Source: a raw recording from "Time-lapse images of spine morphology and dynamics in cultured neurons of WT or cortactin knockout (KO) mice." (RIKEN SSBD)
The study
Cultured neurons from wild-type and cortactin-knockout mice are compared by confocal imaging. Cortactin binds F-actin and Arp2/3 and is concentrated in dendritic spines. One experiment follows spine shape over 80 min; the other, used here, photobleaches GFP-actin in a single spine to follow actin turnover.

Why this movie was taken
It is one wild-type recording, for comparison with knockout ones. Three panels show the same 8.2 x 8.2 µm field (0.027 µm per pixel after 3x enlargement): left, GFP-actin; middle, a red channel inferred to be a cell fill showing volume; right, merge (actin green, red channel magenta). There are 23 frames over 0-333 s, about 15 s apart. Frames 1 and 2 (0 and 15 s) precede the bleach, inferred at about 20-21 s; frame 3 (33 s) is the first after it, so the first 11-12 s are unseen. The targeted spine, inferred from the images, is about 37% from the left and 50% from the top of each panel. Bleach light can also affect the red label. No drug is recorded. Frames are maximum projections of 9 lightly smoothed planes 0.5 µm apart, with fixed contrast, gamma 0.8 and no drift or bleaching correction.

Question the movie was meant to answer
How does the GFP-actin signal in the targeted spine behave after photobleaching, compared with the red channel and neighbouring unbleached regions?

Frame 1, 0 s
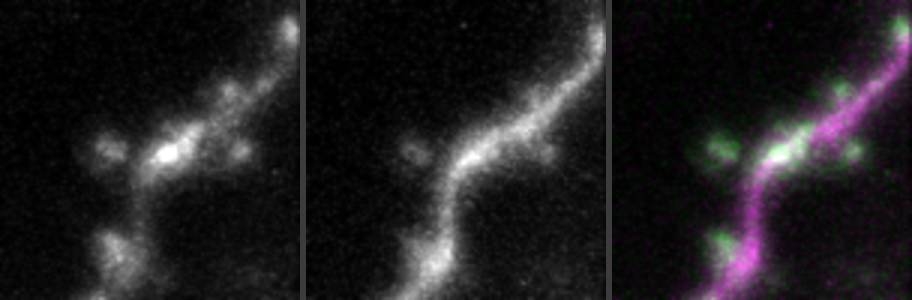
This stretch of wild-type dendrite carries several spines, small protrusions that usually receive excitatory synapses. In spines generally, a dense, Arp2/3-branched actin network supports the head; filaments add subunits mainly near the membrane and lose them deeper inside, so the network can hold its shape while its molecules are replaced within about a minute. A smaller stable pool turns over more slowly. Cortactin, present here, binds F-actin and Arp2/3 and stabilises branches. Bleaching GFP-actin in one spine will test this exchange: returning signal requires unbleached actin to enter through the neck and, for the filament-bound share, to be incorporated as old subunits leave.

Before the bleach, actin is concentrated in the spines. The presumed cell fill is strongest along the continuous shaft, whereas GFP-actin is weak along much of the shaft and enriched in the lateral heads. The targeted spine, standing off the dendrite's bend, has a faint fill but a clear, slightly lobed actin signal, so its actin is high for its volume. Its neck is not resolved, probably because it is too thin and dim. The brightest actin patch overlies the shaft and may be a spine projecting toward or away from the viewer; it and the other heads provide unbleached references.

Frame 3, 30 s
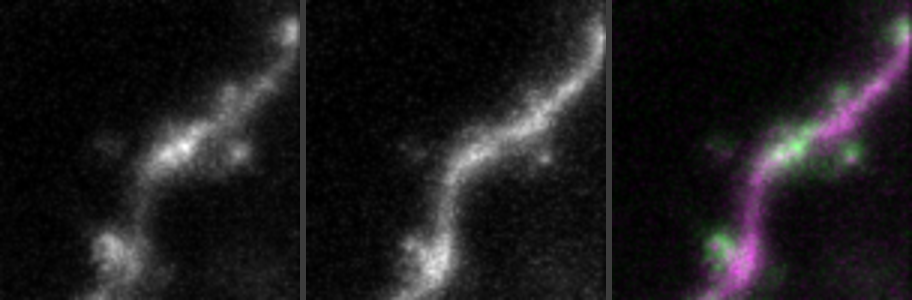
The laser has destroyed most of the GFP fluorescence in the targeted spine, leaving its actin largely invisible but not necessarily removed. The head holds its signal through 15 s, then keeps about a fifth of it at 33 s, while the spine across the shaft and the lower spine stay clear. The faint remainder could be GFP that escaped the bleach or unbleached monomers that entered during the unseen 11–12 s; most filament-bound actin has evidently not been replaced.

The fill in this head has dropped to about a third, so bleach light probably hit the red label too, although shrinkage or a focus shift is possible. A freely diffusing fill usually re-equilibrates through a neck within seconds, so lasting dimness would suggest a restrictive neck or a smaller head. However, the dendrite facing the spine has also lost 20–30% of its fill and its large actin patch about a fifth of its GFP. Stray bleach light, or bleached molecules spreading out of the head, could explain this. The shaft that must resupply the spine is thus itself partly depleted, and the patch is a poor reference.

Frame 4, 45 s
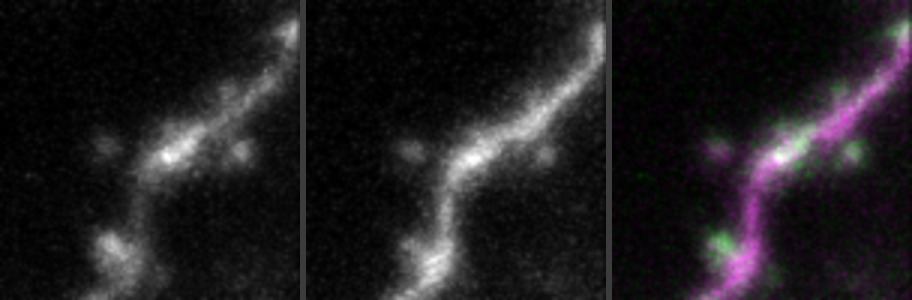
The targeted spine is refilling from the dendrite, and its volume marker is returning faster than its actin. The presumed fill jumps from about a third to nearly nine-tenths of its pre-bleach level and again forms a clear rounded spot, while GFP-actin rises only from about a fifth to two-fifths. The head therefore looks fill-rich in the merge, the reverse of its pre-bleach state. This shows that the head is still there and makes lasting shrinkage unlikely. The simplest reading is that fill molecules diffused in through an open neck. The delay need not mean a restrictive neck, because the fill in the adjoining shaft was low at 33 s as well and recovers in this same step; a focus shift could also contribute.

The actin lag fits a mostly filament-bound pool: unbleached monomers probably enter too, but signal builds up only as bleached subunits leave the network and new ones join. The large shaft-associated patch behaves the same way, its fill almost restored while its GFP-actin still lags. The unbleached spine across the shaft keeps its actin.

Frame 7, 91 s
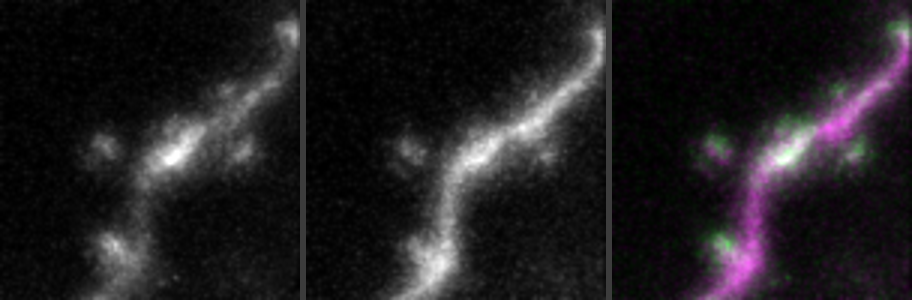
The targeted spine is rebuilding its fluorescent actin pool: over this interval GFP-actin climbs in steps from about 40% to 65% of its pre-bleach level, while the fill in the head fluctuates around its own pre-bleach level. Volume gain therefore cannot easily explain the rise. Unbleached actin is most likely entering through the neck and joining filaments as bleached subunits leave. About half of the lost signal is back roughly a minute after the bleach, so a large exchanging pool is being renewed, but bleached actin still makes up a substantial share of the head.

Actin and fill both shift slightly away from the dendrite, by about 0.1 µm, so the head itself probably moves or changes shape. The two signals keep much the same offset as before the bleach, so assembly on one particular side of the head is not shown.

The unbleached spine across the shaft loses only a little actin and keeps its fill, a change of flicker size. The target brightens without a matching rise there, so its recovery is local. The shaft-associated patch also strengthens, consistent with its own partial bleaching and recovery.

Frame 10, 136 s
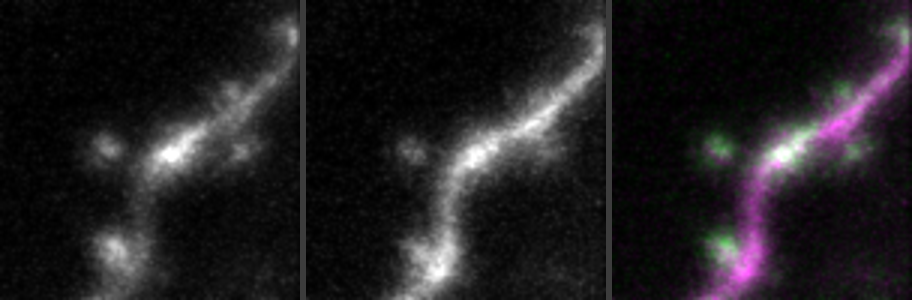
Actin recovery in the targeted spine continues without a plateau: GFP-actin climbs steadily from about 65% of its pre-bleach level at 91 s to about 83% at 136 s. The fill does not rise with it, staying near its pre-bleach level, so the gain is in fluorescent actin for a given volume and the head regains most, though not all, of its original actin-to-fill ratio. The likeliest reading is that bleached subunits are still leaving the network and being replaced, almost two minutes after the bleach. The rise is more gradual than the first steps, as expected when the quickly exchanging share is used up and slower filaments make up more of the remainder, but one spine cannot separate two pools.

The unbleached lower spine shows that a network can be remodelled without a bleach: its actin thins and spreads by 106 s, then regains about a fifth and gathers into a rounded cluster by 136 s. Local assembly and disassembly probably drive this, although head tilt could contribute. The spine across the shaft has lost about a fifth of its actin since the start, with its fill dipping only at 136 s, so some real actin loss is possible there.

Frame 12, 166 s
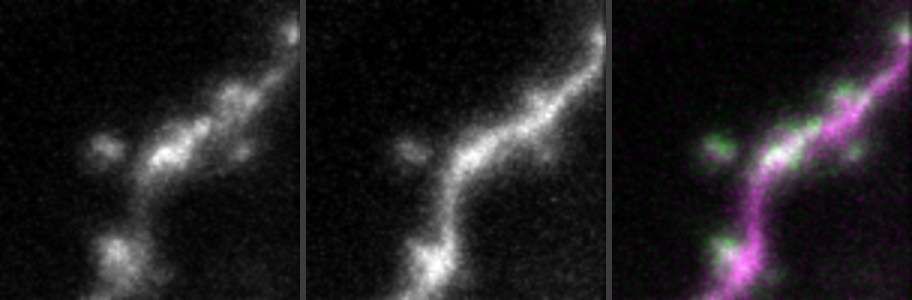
Fluorescent actin is still accumulating in the targeted spine: GFP-actin goes from about 83% of its pre-bleach level at 136 s to about 93% at 166 s, so entry still exceeds loss. The fill now rises by a similar or larger amount and the head looks slightly broader, so part of this gain may come from more head volume or a change of tilt instead of replacement of bleached subunits. The actin-to-fill ratio stays about a fifth below its starting value, which leaves room for filaments that have not yet exchanged.

Unbleached regions keep remodelling. Actin on the upper side of the shaft, beyond the large patch, strengthens by 151 s and forms a broader cluster by 166 s, about 40% above its 136 s level. The fill bulges there too, so a spine head may be enlarging or tilting into view, not just adding filaments. The large shaft-associated patch loses its sharp peak and spreads along the dendrite, while the lower spine's actin tightens, then broadens. Actin in the spine across the shaft fades at 151 s and partly returns, so the deepest part of that dip was not lasting loss.

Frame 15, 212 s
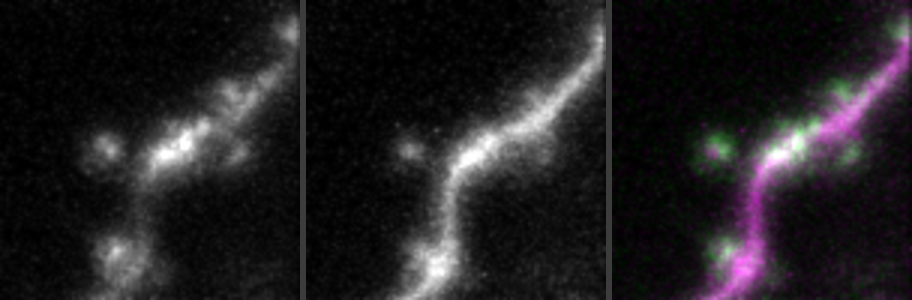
The targeted spine regains its original actin brightness in this interval: GFP-actin rises slowly to its pre-bleach level by about 197–212 s, roughly three minutes after the bleach. Its shape changes meanwhile: the signal spreads at 182 s, tightens into an oblique patch at 197 s and is rounder, with an off-centre peak, by 212 s. The fill dips, then ends nearly a fifth above its own starting level, so the head probably holds somewhat more volume than before. Per unit of fill, actin is therefore still about a tenth short of its pre-bleach value, close to the flicker. Most bleached subunits have thus been replaced, with a small slow remainder possible.

On the upper side of the shaft, the actin cluster and the fill bulge reach their peak at 182 s, about 45% and 25% above the start, then weaken together by 212 s as the bulge flattens. This unbleached site therefore swells and subsides within about a minute, favouring a reversible shape or tilt change over lasting spine enlargement. The large shaft-associated patch keeps its place, but its actin peaks split, merge and split again, while the lower spine's actin condenses and then loosens. Both fit local filament turnover, although noise and small focus shifts could contribute to the finer pattern.

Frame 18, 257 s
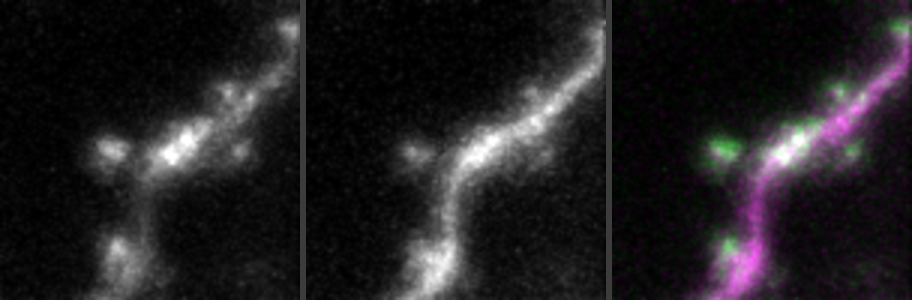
The targeted spine now accumulates actin beyond its original level: GFP-actin rises from about pre-bleach brightness at 212 s to about a third above it by 257 s, drawing into a compact, transversely broad patch. The fill rises as well, to about 40% above its starting level, so the actin-to-fill ratio is simply back near its pre-bleach value. The head has probably gained volume and filled it with actin in proportion, although tilt could contribute; replacement of bleached subunits alone would restore the old level, not exceed it. In other FRAP work most bleached spines enlarged over about five minutes, with actin signal overshooting [PMC4122166], so the bleach light may have provoked this, but spontaneous growth is also possible.

On the upper side of the shaft, actin and fill together resolve into a small bump by 257 s, supporting a reversible shape, tilt or focus change there. The lower spine's actin spreads at 242 s, then concentrates at its upper end, while the large shaft-associated patch smooths and splits again. The lower spine and the spine across the shaft do not brighten overall, so the target's gain is local.

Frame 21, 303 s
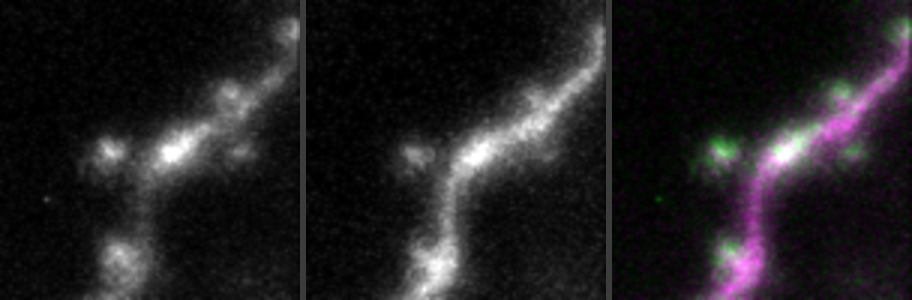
The targeted spine now holds a true plateau, with actin subunits probably entering and leaving its network at similar rates. GFP-actin loosens slightly at 272 s and is again a compact patch at 288–303 s, staying about 30% above its pre-bleach level. The fill fluctuates but also stays some 30–45% above its own start. The larger actin content reached by 257 s has therefore lasted for at least 45 s, and it comes with more head volume, so the extra brightness does not mean a denser network. Any slowly exchanging actin that is still bleached is hidden by this gain.

The large shaft-associated patch changes more persistently: its two actin peaks merge by 272 s into one, nearer the dendrite's bend, which lasts through 303 s. The fill is also bright there, so local thickness or a spine seen end-on may contribute alongside filament rearrangement. On the upper side of the shaft, actin and fill keep a rounded bump through 303 s, favouring a real spine head there. The lower spine's actin broadens, tightens and broadens again, and the spine across the shaft stays faint, without net change beyond flicker.

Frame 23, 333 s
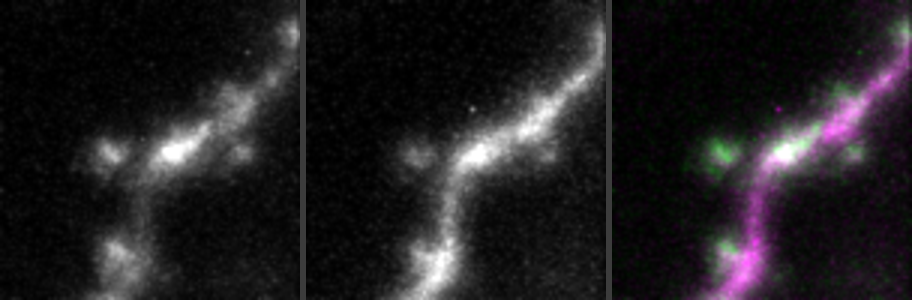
The targeted spine ends with more actin than it began with, but its growth has stopped and begun to reverse. GFP-actin is compact at 318 s and slightly dimmer and oblique by 333 s, about a fifth above its pre-bleach level, while the fill falls to a similar excess and becomes more diffuse. Actin and fill therefore decline together, keeping the actin-to-fill ratio near its original value, which points to a small loss of volume, tilt or focus, not loss of actin alone. No bleached stable pool is visible at the end, but the added actin could hide one, and cortactin's contribution needs the knockout comparison.

On the upper side of the shaft, the bump flattens in both channels, with its actin now looser and closer to the shaft. The spine across the shaft meanwhile regains a compact spot in both channels by 333 s. These opposite changes probably reflect shape, tilt or focus, and show that its earlier dimming was largely not lasting actin loss. The large shaft-associated patch keeps one main peak but elongates along the dendrite, consistent with continued filament rearrangement.

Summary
A dendritic spine keeps its actin-rich head while replacing the subunits within it: actin enters from the dendrite through the neck, joins filaments and later leaves. In this wild-type neuron, GFP-actin was enriched in several heads relative to the presumed fill. The laser, at about 20-21 s, left the targeted head with about a fifth of its GFP-actin and a third of its fill at 33 s. The fill was nearly restored by 45 s while actin stood at about 40%, showing that the head persisted and was connected to the dendrite. Actin then climbed steadily, to about 65% at 91 s, 83% at 136 s and its pre-bleach level by about 200 s, most likely because unbleached subunits replaced bleached ones in filaments. From 212 to 257 s actin and fill rose further, to about 30-40% above their starting levels, held there through 303 s and eased to about 20% by 333 s, so the head probably gained volume and actin in proportion. Unbleached spines and the shaft-associated patch also rearranged throughout. Cortactin probably helps stabilise branches, but this recording alone cannot test that.

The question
GFP-actin in the targeted spine fell by about 80%, regained half of the loss about 65 s after the bleach, and kept rising until about 257 s, overshooting its original level. The fill returned much sooner (45 s) and stayed near its starting level through about 151 s, so volume gain cannot easily explain the actin recovery up to then; after about 200 s both rose, and the actin-to-fill ratio reached its pre-bleach value by about 242 s. The unbleached lower spine and the spine across the shaft showed no matching drop and recovery, while the shaft-associated patch lost about a fifth and recovered, so it is a poor reference. The movie answers the qualitative question clearly, but kinetics and stable fraction only partly: the first 11-12 s are unseen, the head's volume changed, and this is one spine. Total field signal did not fall progressively, so imaging bleaching looks small. The one knockout recording in this dataset recovers on a similar course (about 70% at 91 s, 85% at 136 s); other work also found unaltered basal spine actin turnover without cortactin [PMC8303107]. Frames at 15, 33, 45, 91, 136, 212 and 257 s are decisive.

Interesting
1. The targeted spine overshot in both channels by 257 s. Spine enlargement after bleaching has been reported [PMC4122166], but an unbleached spine on the upper side of the shaft also swelled by about 45% in actin and 25% in fill at 182 s, and one unbleached spine in the knockout recording grew similarly. Bleach-induced growth and spontaneous fluctuation are both possible; confidence is moderate for the gain, low for its cause. Test: compare bleached, mock-bleached and unbleached spines over ten minutes using the fill for correction.

2. Actin recovery was slow: half took about a minute, against a mean time constant of about 17 s in one set of cultured spines with wide variation [PMC4122166]. Cooler recording conditions, a more stable network or a depleted local supply could explain it; confidence is low to moderate. Test: repeat with temperature control, subsecond early frames and a monomer-only actin mutant.

3. The fill was still low 11-12 s after the bleach, although diffusion into spines often takes only seconds. The adjoining shaft had also lost 20-30% of its fill, so depletion of the source, not only a restrictive neck, may explain the delay; confidence is low. Test: bleach the fill alone with subsecond imaging, then measure the neck by super-resolution.

4. The large shaft-associated actin patch stayed in place while its peaks split and merged, with one main peak from 272 s. It could be an end-on spine or an actin patch within the shaft, renewed at a fixed site. Confidence is moderate for persistence, low for identity. Test: inspect the original z-planes, label postsynaptic PSD-95, and bleach the patch itself.

